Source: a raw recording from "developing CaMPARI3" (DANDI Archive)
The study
CaMPARI is a fluorescent calcium sensor that violet light converts permanently from green to red while calcium is high. It also dims reversibly when it binds calcium, the opposite sign to GCaMP. To develop CaMPARI3, the authors expressed CaMPARI1 and candidate variants in mice with viral vectors and compared them by two-photon imaging of living visual cortex.

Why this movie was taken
It is one of many recordings made to compare variants, not chosen for what it shows. Mouse phpV7-3 received variant 7 by retro-orbital injection of a PHP.N-capsid virus. Visual cortex, 90 µm deep by the recording's name, 950 nm, during visual stimulation of unrecorded type and timing. Left: fluorescence. Right: same area, dimming below each pixel's 85th percentile in noise units, shown white. The clip runs 0 to 59.6 s, 150 frames 0.4 s apart, each averaging 12 raw frames (1-1800 of 9640). It is a 172x172 px crop of 512x512, enlarged 2-fold, smoothed in time and space, and placed to include the clearest local dip in the authors' traces. Contrast is fixed; scale not recorded. Motion and bleaching are uncorrected; flickering mottle is noise, and movement, bleaching, stray light or vessel shadows can also show.

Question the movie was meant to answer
Does this variant's fluorescence change during visual stimulation, and if so where and when?

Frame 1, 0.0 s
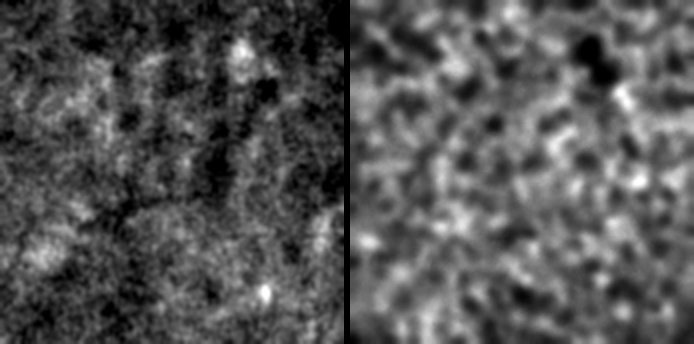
This is superficial visual cortex, where at about 90 µm the tissue is probably layer 1 grading into upper layer 2, mostly apical dendrites and incoming axons with few cell bodies. Infected cells carry variant 7 of CaMPARI. When visual input drives a neuron, spikes and synaptic currents open calcium channels. The sensor binds the calcium that enters and dims, then recovers as pumps and buffers clear it. No violet conversion is described for this clip, so the test is whether that reversible dimming appears during stimulation.

Expression looks diffuse and weak, as expected of neuropil: a faint haze with a few brighter patches and two compact bright structures, which may be a small soma or a dendrite in cross-section. Dark, branching gaps are probably blood vessels or their shadows, with unlabelled cell bodies possible among the smaller ones.

The larger compact structure coincides with the blackest spot in the dimming map, so it starts near its own reference brightness, which fits low calcium there. Almost all the other tissue starts below its reference level, by about 5% of the recorded signal. High calcium across the neuropil could do that, but this is also the opening of the recording, when light or detector may not have settled, so the dimming alone is not a visual response. The pale mottle on top of it is noise-like.

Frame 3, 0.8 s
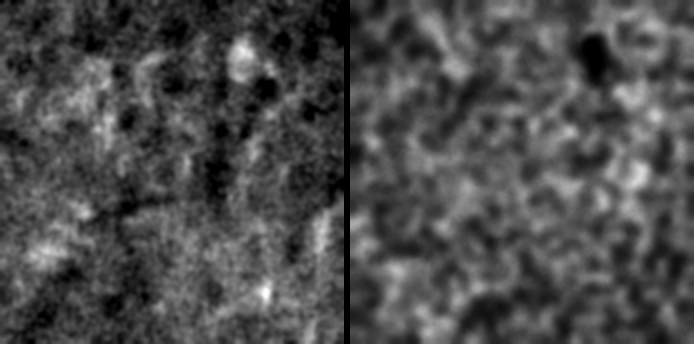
The neuropil shows no calcium response over this 0.8 s; it begins to move the other way. A visually driven volley through the labelled dendrites and axons should make the sensor dim together across a process or a patch of tissue. Instead the dimming map weakens a little over the whole field as fluorescence climbs toward its reference level, and most of its small pale spots fade or rearrange as noise does.

The larger compact structure, perhaps a small soma or thick dendrite, stays bright and remains the most strongly undimmed spot, so its calcium shows no sign of rising. The dimmed patch beside it softens and spreads rather than deepening, which does not look like a growing calcium signal.

One small pale patch, in faintly labelled neuropil beyond the central dark gap, keeps its place through the interval but weakens. It could be a local calcium rise already decaying in a few fine processes, but smoothing in time would also make noise persist this long. The vessel-like gaps hold their positions, so no large tissue shift has occurred.

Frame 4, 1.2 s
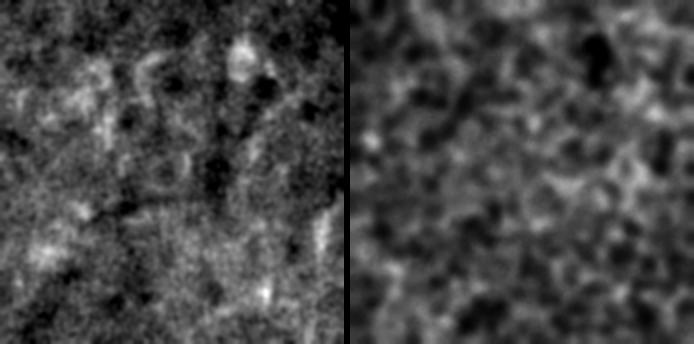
The labelled neuropil still shows no calcium response, and the change now clearly runs the wrong way: averaged over the field, fluorescence has come closer to its reference level at every step so far. This could be calcium settling after activity before the clip, or the light, detector or sensor settling in the recording's first seconds. All the labelled tissue shares it, so it says nothing about single cells.

The small patch of dimming beyond the central dark gap keeps fading, which weakens the case for a local calcium rise there. Another pale patch persists, but it lies along the edge of that gap, which is probably a vessel. Blood flow or slight vessel movement could dim the signal there without any neuron firing.

The larger compact structure remains bright and strongly undimmed, so the possible soma or thick dendrite still gives no sign of calcium entry.

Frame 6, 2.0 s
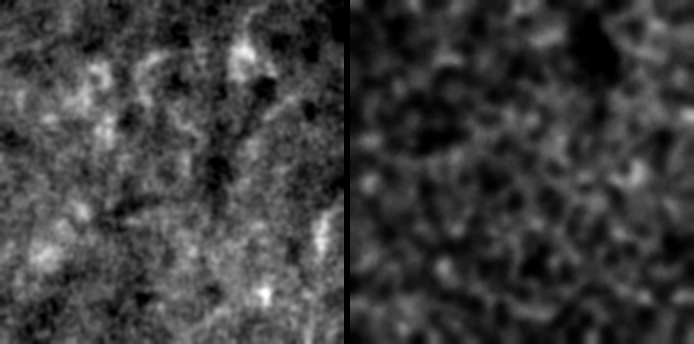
The labelled tissue brightens toward its reference level almost everywhere, the opposite of what calcium entry does to this sensor, and the dimming map darkens steadily over 0.8 s.

Falling calcium across the neuropil could do this. So could settling of the light, the detector or the sensor's own brightness as the recording starts. A shift of the brain is less likely: vessels and processes keep their places and their pattern, and brighter structures simply gain more than darker ones. A thin process running from the larger compact structure toward the edge of the field, and the oblique process near the neighbouring dark gap, show better because they brighten with everything else.

The undimmed zone around the compact structure grows as the tissue around it recovers. With a process attached, it is more likely a small soma or branching dendrite than an isolated cross-section. It gains less than its brightness would predict from a change of light alone, a first hint that it does not follow the neuropil exactly. No visual response is evident.

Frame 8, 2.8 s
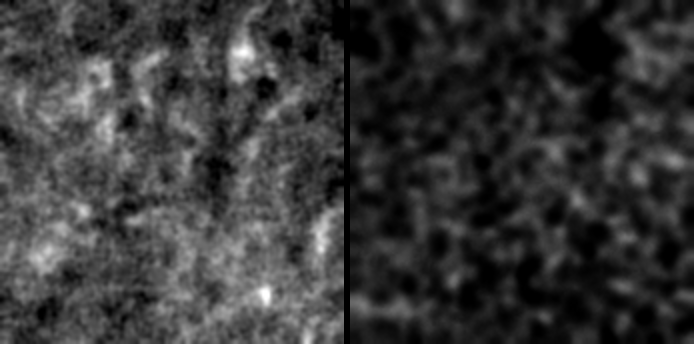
The neuropil keeps brightening toward its reference level, so the sensor is still moving opposite to a calcium response. The dimming map darkens again by 2.4 s and slightly further by 2.8 s, across unrelated patches of tissue. Such a smooth, shared rise is as well explained by light, detector or sensor settling at the start of a recording as by many neurons lowering their calcium together. Fine structure stays in place and in proportion, so nothing here calls for movement in depth.

The clearest dimmed patch, in neuropil between the central gap and the edge structure, shrinks and weakens while a fainter one appears beside it; this is no more than the mottle does elsewhere. A faint elongated dimmed band persists in a dark, weakly labelled corner, where a vessel could explain it as well as active processes.

The possible soma and its process stay bright, with no sign of calcium entry.

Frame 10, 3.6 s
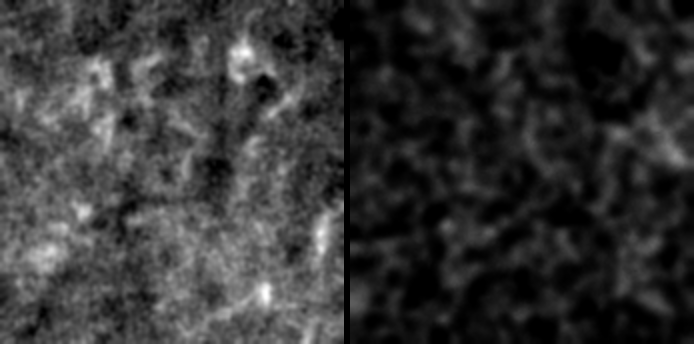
The neuropil still moves opposite to a calcium response: the dimming map darkens again, mostly between 3.2 and 3.6 s, so fluorescence comes closer to its reference level. The whole field shares the rise without a measurable change in its fine pattern, which again suits a settling signal or a calcium decline common to the neuropil.

A thin process runs from the smaller compact structure, which is therefore probably a dendrite or small cell with a neurite. The larger structure looks like a rim curving around a dimmer centre, probably a soma whose nucleus lacks sensor.

One exception to the brightening is a dimmed patch in weakly labelled neuropil beyond the oblique process, which persists, strengthens a little against its recovering surroundings and merges into a band. Local calcium entry in a few fine processes is possible, but the patch is small and weak enough to be mottle, and it must outlast the next frames to count. The dimmed corner band fades.

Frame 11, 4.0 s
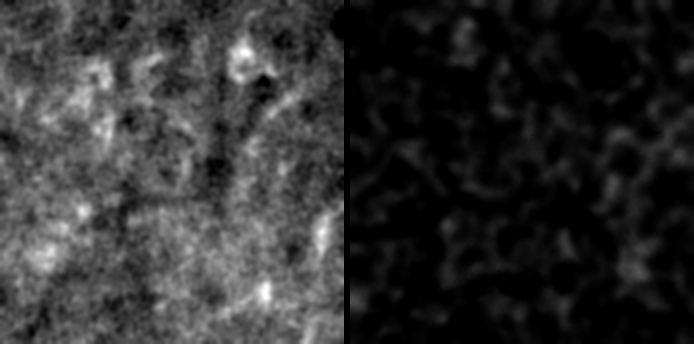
The neuropil comes still closer to its reference brightness, so the sensor again gives no sign of a shared calcium rise. The dimming map darkens nearly everywhere in a single 0.4 s step, and only thin, broken mottle remains.

The dimmed band beyond the oblique process, which I had kept open as possible local calcium entry, loses most of its strength and breaks into fragments. Calcium clearance in a few fine processes could do this, but the band fades along with the unrelated tissue around it, so noise on the shared change explains it more simply. The oblique process reads as a longer curve beside the central gap, as a neurite would when its own brightness recovers with the tissue.

A faint dimmed patch gathers in neuropil beside the edge structure. It is barely stronger than the mottle, so it would have to deepen or last to count as activity. The possible soma stays bright and undimmed.

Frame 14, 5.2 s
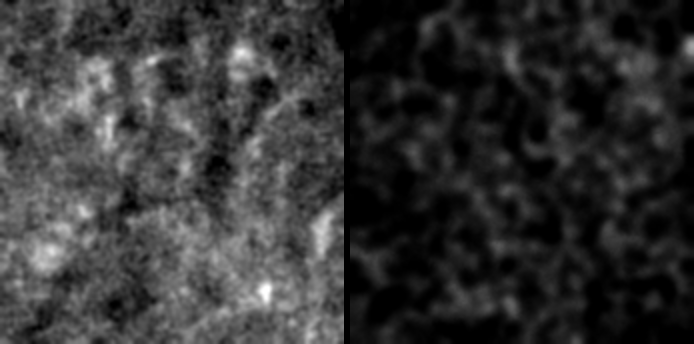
The neuropil now dims, the direction calcium entry would produce, for the first time in the clip. Fluorescence is closest to its reference level at 4.4 s, then the dimming map lightens across the field at 4.8 s and more strongly by 5.2 s. A visually driven volley could begin this way, but the dimming is still shallow, about 1% of the recorded signal.

The dimming is not even. It is strongest around the possible soma and the tissue beside it: the cell's side branch loses more than twice what its brightness predicts from the shared change, and the cell body itself slips slightly further than its share by 5.2 s. Calcium entering a dendrite and then the cell could start like this. The outlines of the rim and branch soften because they dim, while vessels and processes elsewhere keep their pattern, so no shift of focus is needed.

A compact dimmed spot appears abruptly at the field edge and must persist to count. The faint patch beside the edge structure disperses, so it was probably noise.

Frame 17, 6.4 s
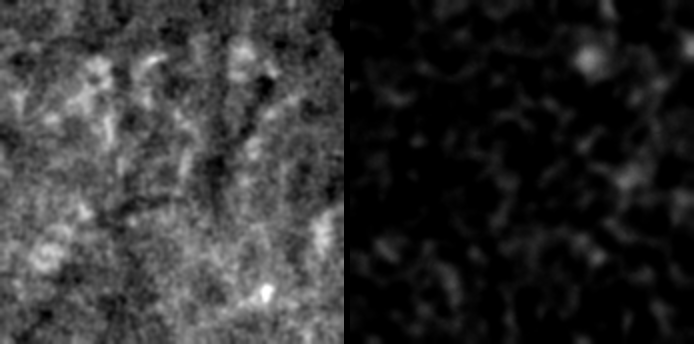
The possible soma, the larger compact structure, dims further while most of the neuropil returns toward its reference brightness, the best candidate for local calcium entry so far. The dimming begins as a diffuse patch over its upper edge and side branch at 5.6 s, then centres on the cell body at 6.0 s and sharpens by 6.4 s, when its fluorescence is visibly weaker. A build-up over about 1 s could reflect calcium accumulating during spiking.

The side branch is at its lowest at 5.6 s and has partly recovered by 6.4 s while the cell body keeps falling. That order would suit a dendrite leading its soma, although the branch is small and noisy.

Movement is a weaker rival than it might seem: the tissue does not shift sideways, and the pattern of vessels and processes stays the same while this cell darkens. A small local displacement in depth cannot be ruled out. Lasting dimming followed by recovery would favour calcium.

Most of the neuropil dimming that might have been a volley has gone by 6.4 s, so it was not sustained. A weaker patch persists beyond the oblique process. The edge spot also persists, but in weakly labelled tissue.

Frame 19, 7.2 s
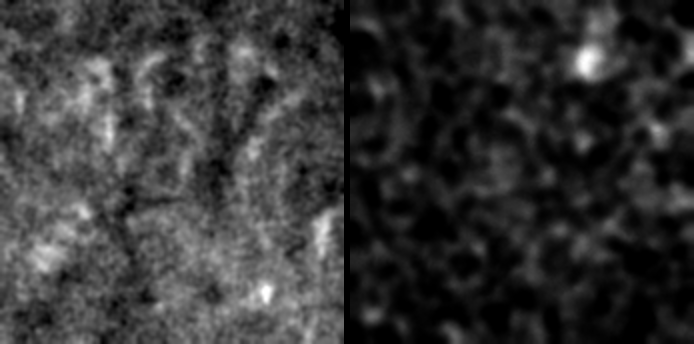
The possible soma dims further, strengthening the case that calcium is entering this cell. The dimming builds in place, modestly by 6.8 s and more steeply by 7.2 s, while the cell's fluorescence fades to a weak remnant. Growth over about 2 s would fit repeated spiking that brings in calcium faster than it is cleared, with the sensor's binding kinetics probably slowing the rise.

The loss is roughly in proportion to brightness across the cell body, as calcium binding to sensor spread through the cytoplasm would give. A sideways displacement would instead dim one edge and brighten the other, and the cell does not move measurably. The process leaving the cell opposite its side branch also dims at 7.2 s, which suggests that the signal extends into a neurite.

The neuropil dims too by 7.2 s, but shallowly and across unrelated patches. Calcium in shared inputs, a light change or blood volume could do this, and each would take only a minor part of the soma's loss. The patch beyond the oblique process weakens. Recovery of the soma remains the missing test.

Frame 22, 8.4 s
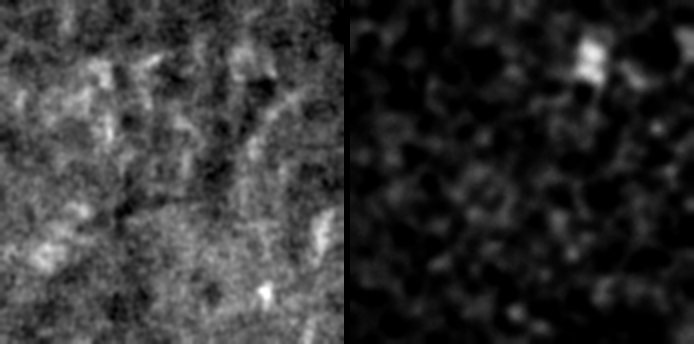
The possible soma reaches its lowest fluorescence and may be starting to recover, as expected if calcium entry has slowed and pumps are clearing what entered. Its dimming strengthens by 7.6 s, holds near that level while spreading toward its lower edge at 8.0 s, then weakens at 8.4 s. At its deepest the cell is about 10% below its reference recorded signal, against less than 3% for the field. A rise of nearly 3 s with a brief plateau would suit a spike burst read by a slow sensor, but a single weaker time point is not yet a recovery.

The dimmed zone covers the whole cell body, and although it splits into two lobes at 8.4 s the cell stays in place. Its dim centre, probably a sensor-poor nucleus, is a standing feature of the cell, so seeing the ring again is not evidence of a changed plane.

The neuropil dims slightly at 7.6 s, then returns toward its reference brightness, and the patch beyond the oblique process fades. The deep change is therefore confined to this cell and perhaps its neurites. The shared dimming is too shallow to call a volley.

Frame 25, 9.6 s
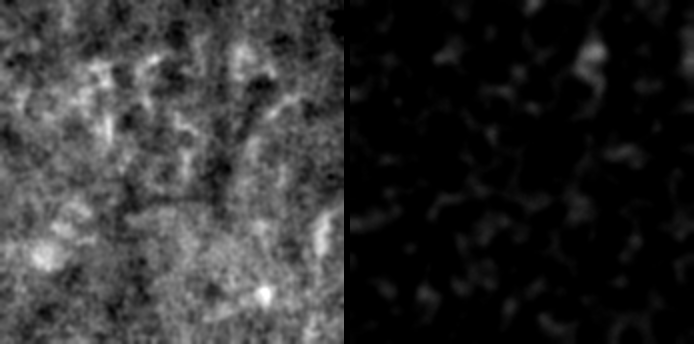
The possible soma is now recovering, the reversal I was waiting for: its dimming falls at each step from 8.4 to 9.6 s, first in the lower lobe and then in the upper, and its fluorescence returns. About half the loss has gone by 9.6 s, so the event has a rise of nearly 3 s and an unfinished decay with a half-time near 1.6 s. Calcium entering during a burst and then being pumped out while the sensor unbinds could produce this, probably in one neuron.

The recovery is not purely local. The neuropil also brightens toward its reference level over the same steps, and scaled to the cell's brightness that would account for well under half of what the soma regains. Light level, blood volume or shared calcium could each supply that part. A faint dimmed strand trails from the soma around the undimmed spot below it; this could be a neurite carrying calcium, but it is no stronger than mottle.

No volley appears in the neuropil.

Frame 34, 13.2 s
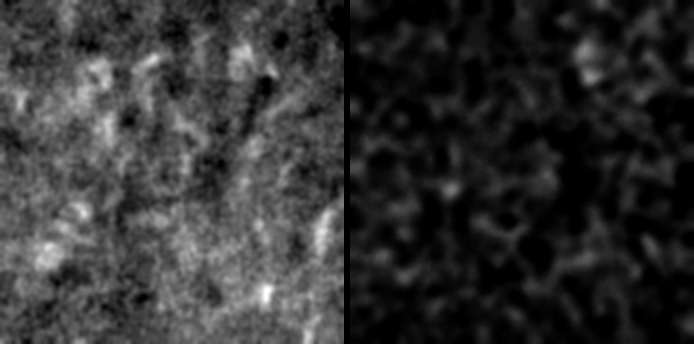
The possible soma completes its recovery: its dimming falls to faint fragments by 10.4 s and is essentially gone by 11.2 s, with its fluorescence restored. The episode lasted about 6 s from its first slip near 5 s, with half the loss regained 1.6 s after the trough. Sensor unbinding probably sets much of that pace: purified CaMPARI1 releases calcium at 0.29 per second, a half-time of about 2.4 s (PMC6202339), though variant 7 may differ. The cell shows its ring at 10.8 to 11.2 s yet is undimmed, so a plane through a sensor-poor nucleus does not explain the earlier dimming. The neuropil also reached its reference level then, so part of the recovery was shared.

Between 12.0 and 12.8 s the whole field dims by about 2% of the recorded signal, in all regions alike and with its fine structure preserved. Calcium in shared input, blood volume or light level could each do this; loss of focus is not evident. Within that haze the soma and its side branch dim further from 12.8 to 13.2 s, more than their brightness predicts, the soma in two lobes. This may be a second calcium rise, but it is still weaker than the first.

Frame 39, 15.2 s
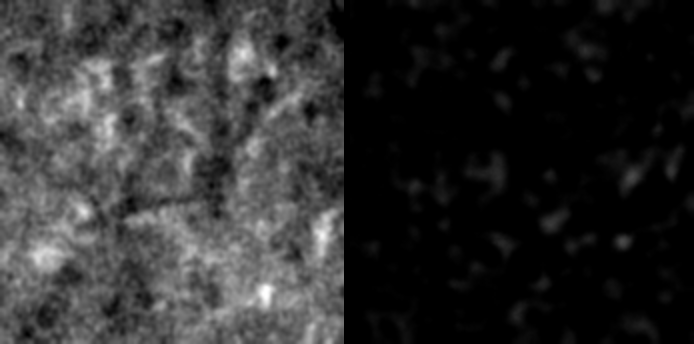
The possible soma's second dimming fades without growing into an event like the first. It reaches about 60% of the first one's depth and holds from 13.2 to 14.0 s as its two lobes fuse, then weakens to faint fragments at 15.2 s. A brief calcium rise, cleared as the sensor unbinds, could do this, and at 14.0 s the cell is still fully dimmed while the neuropil has begun to recover. A short dimmed spur at 13.6 to 14.0 s runs to the side branch, which loses as large a fraction of its signal as the cell body and then recovers. That fits calcium in a neurite of this cell.

The neuropil returns close to its reference brightness together and without a change in pattern. The shared dimming was therefore brief and field-wide; calcium in many fine inputs, light or blood volume remain open as its cause, and part of the soma's recovery is probably shared.

Two small dimmed patches persist beyond the oblique process. They are no stronger than mottle that has come and gone there before.

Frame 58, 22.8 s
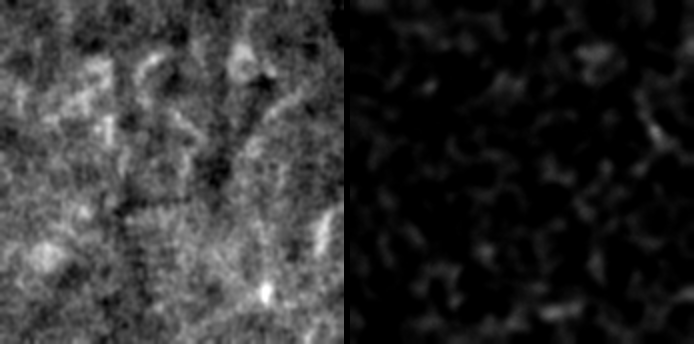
The possible soma shows no new calcium event comparable to the first, although a weak dimming returns over it by 22.8 s. It also carried a faint patch at 16.4 s, which had gone by 17.6 s. The returning dimming starts near 20.8 s, eases at 21.6 s and deepens again by 22.8 s, with the side branch dimming alongside. It could be the start of calcium entry, but it must deepen or last to count.

The neuropil fluctuates together by about 1% of its recorded signal: it is almost fully at its reference level at 17.6 s, dims by 19.2 s and slightly more by 20.4 s, recovers by 21.6 s, then dims again. The tissue keeps its place and fine pattern throughout, so shared calcium, light level or blood volume are likelier causes than movement in depth. The soma hardly dims during the first part of this, from 18.8 to 20.0 s, so its earlier dimmings were not simply exaggerated copies of every shared change.

A narrow dimmed streak beyond the oblique process strengthens from a faint curve at 21.6 s. It could be an active neurite or a chance alignment of mottle.

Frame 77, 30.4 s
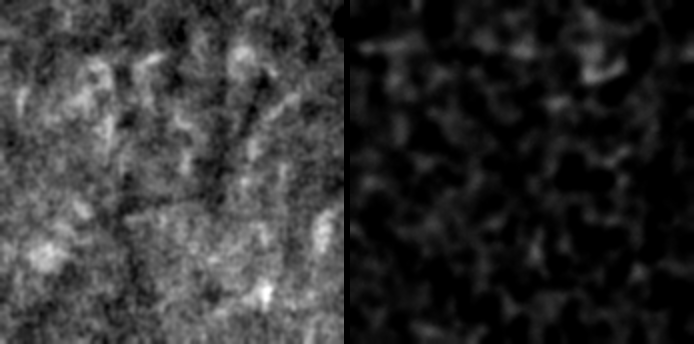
The possible soma's weak dimming lasts long enough to count as a candidate calcium event. Between 22.8 and 25.2 s it spreads from the upper part of the cell to a rounded patch matching the cell body, which fits calcium throughout the cytoplasm, and the side branch dims with it around 24 s. At its deepest it is about half the first event, perhaps reflecting fewer spikes. The soma is still well below reference at 25.6 s, when most of the neuropil has recovered, and it has only a faint trace left by 26.4 s.

After a quiet spell through 28.0 s, the neuropil dims broadly at 29.2 and 30.4 s, again with its pattern intact, so focus need not be involved. The soma dims with it to the depth of the 24 s event. This dimming is different in form: it starts as a spot and becomes a hook along the lower rim and side branch, where the branch loses its largest share since the second event. The cell does not shift, so calcium in a neurite is likelier than a displaced edge.

The streak beyond the oblique process fades by 25.2 s, so it showed no sustained activity.

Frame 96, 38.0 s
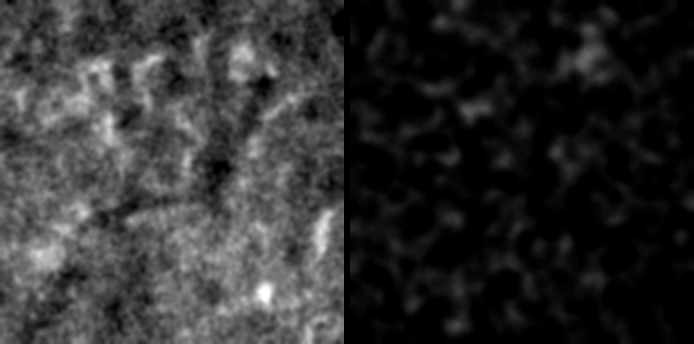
The possible soma has its most distinct dimming since the first event, probably another bout of calcium entry. A compact spot forms over the cell body by 31.6 s. By 32.0 to 32.8 s it is a strong oval patch, while the cell's fluorescence weakens and the surrounding neuropil dims no further. The side branch was already dimmed before this and recovers by 32.4 s as the cell body reaches its lowest level, so the hook was probably the start of this event, in the same order as the first. A dimmed tail remains toward the branch at 32.8 s, where calcium in a neurite is possible, but the branch itself is no longer strongly dimmed.

Recovery begins locally: the patch weakens into two lobes by 34.4 s while the neuropil is still mottled, as calcium clearance would produce. By 35.6 s the whole field is back near reference, so the rest is partly shared.

At 38.0 s a patch returns over the soma amid broad, shallow neuropil dimming. It is about as deep as the 24 s episode, so it deserves the same candidate status if it outlasts the neuropil. With stimulus timing unknown, neither event can be called a visual response.

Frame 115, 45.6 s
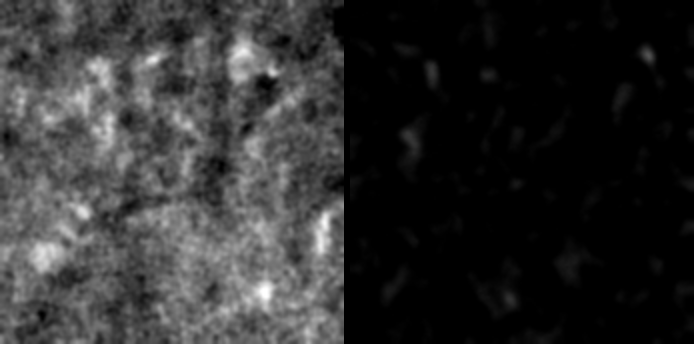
The possible soma's dimming at 38.0 s outlasts its surroundings and then clears, so it probably marks another small calcium rise. At 38.8 s the cell is still well below reference while the neuropil is almost back, and by 39.2 to 39.6 s only a faint trace remains. The size and pace resemble the 24 s episode, and a decay of about 2 s suits calcium clearance read through slow unbinding. Only shallow mottle returns at 40.4 to 41.6 s.

By 43.2 to 44.4 s almost all the tissue is at or above its reference brightness. The soma is at its brightest, well beyond the shared rise, and its side branch and the short process on the opposite side brighten too. Low calcium in the cell and its neurites fits, because this sensor is brightest when it is calcium-free; nothing else in the tissue changes shape.

At 45.6 s small dimmed patches appear along the oblique process and beside a paired structure. They are weak and brief enough to be noise. No volley or new soma event appears.

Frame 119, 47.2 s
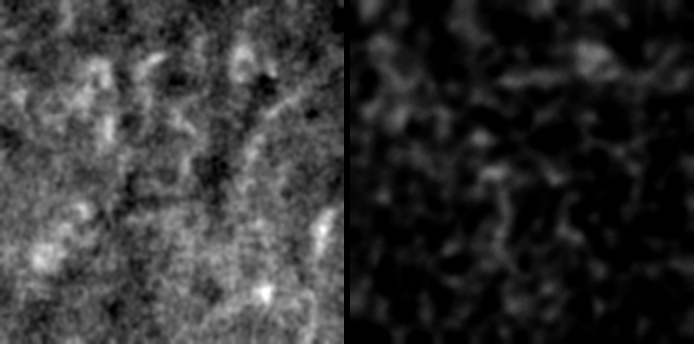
The possible soma starts to dim again, perhaps another bout of calcium entry. It loses signal from 46.0 s, a faint patch covers the cell body by 46.4 s, strengthens at 46.8 s and extends toward the side branch by 47.2 s. The drop takes about 1.5 s, and the branch falls with the cell. It is still shallower than the strongest events, so it must deepen or outlast its surroundings to count.

The neuropil dims in the same steps, across all regions, so part of this is shared. The soma's drop is about three times what its brightness predicts from that shared part. A visual volley could recruit both the fine inputs and this cell, but a fall in light or a rise in blood volume could supply the shared component. The tissue neither shifts nor changes its pattern of vessels and processes, so a move to another plane is not needed.

The patches along the oblique process and beside the paired structure break up by 46.4 s, so they showed no sustained neurite activity.

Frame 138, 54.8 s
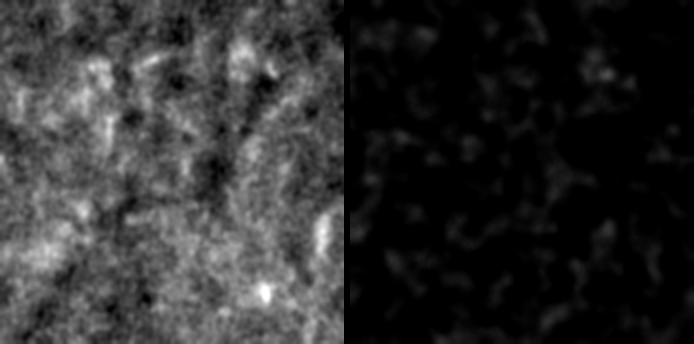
The possible soma dims twice, most simply from two bouts of calcium entry. The dimming I was watching at 47.2 s deepens into a compact patch over the cell body by 48.4 s and persists at 49.6 s, when most of the neuropil has returned toward reference, so it meets my test of outlasting its surroundings. It is nearly clear at 50.8 s, but dimming is already returning by 51.2 s, and a second strong patch fills the cell at 52.0 to 52.4 s. This one stops halfway: about half the loss remains from 53.2 to 54.8 s, with a small spot left toward the side branch, while the neuropil is close to reference. A few late spikes could hold calcium up, or unbinding may be slow. The side branch dims with the first bout but not noticeably with the second.

The neuropil dims broadly with both bouts, with its fine structure intact, yet other comparably bright structures lose only their proportional share, so a uniform light change cannot explain the soma. Shared synaptic input may drive both the neuropil and the cell; light or blood volume remain possible for the neuropil part.

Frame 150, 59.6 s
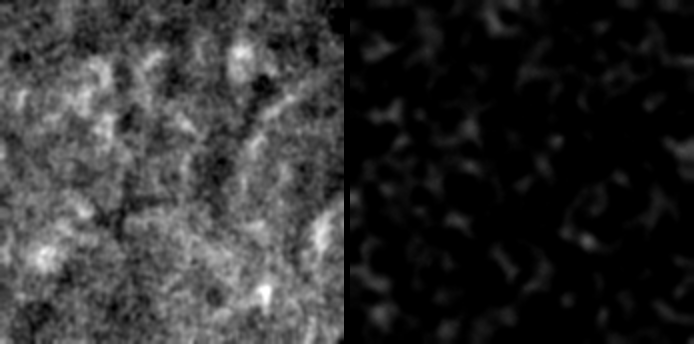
The possible soma finishes clearing its last dimming and stays quiet, as expected if its calcium has returned to baseline. Only a faint, ring-like trace remains at 55.6 s, and by 57.2 s the cell is bright, with a thin process on the side away from its side branch.

The neuropil nears its reference brightness at 57.2 s, then dims in shallow, scattered patches through 59.6 s. This time the soma slips only by about its proportional share, so the shared dimming is not always accompanied by a response in the cell. No patch persists long enough to suggest a volley, and the pattern of processes does not change beyond noise.

Over the minute, one probable cell dims repeatedly and recovers within seconds, most clearly at 7 to 8, 32 to 33, 48 to 49 and 52 s, and less deeply near 13.5, 24, 30 and 38 s. Most of these coincide with shallower dimming of the whole neuropil, which the cell exceeds about threefold. Calcium entry is the likeliest cause of the excess. What makes the shared part is undecided, and without stimulus timing these events cannot be called visual responses.

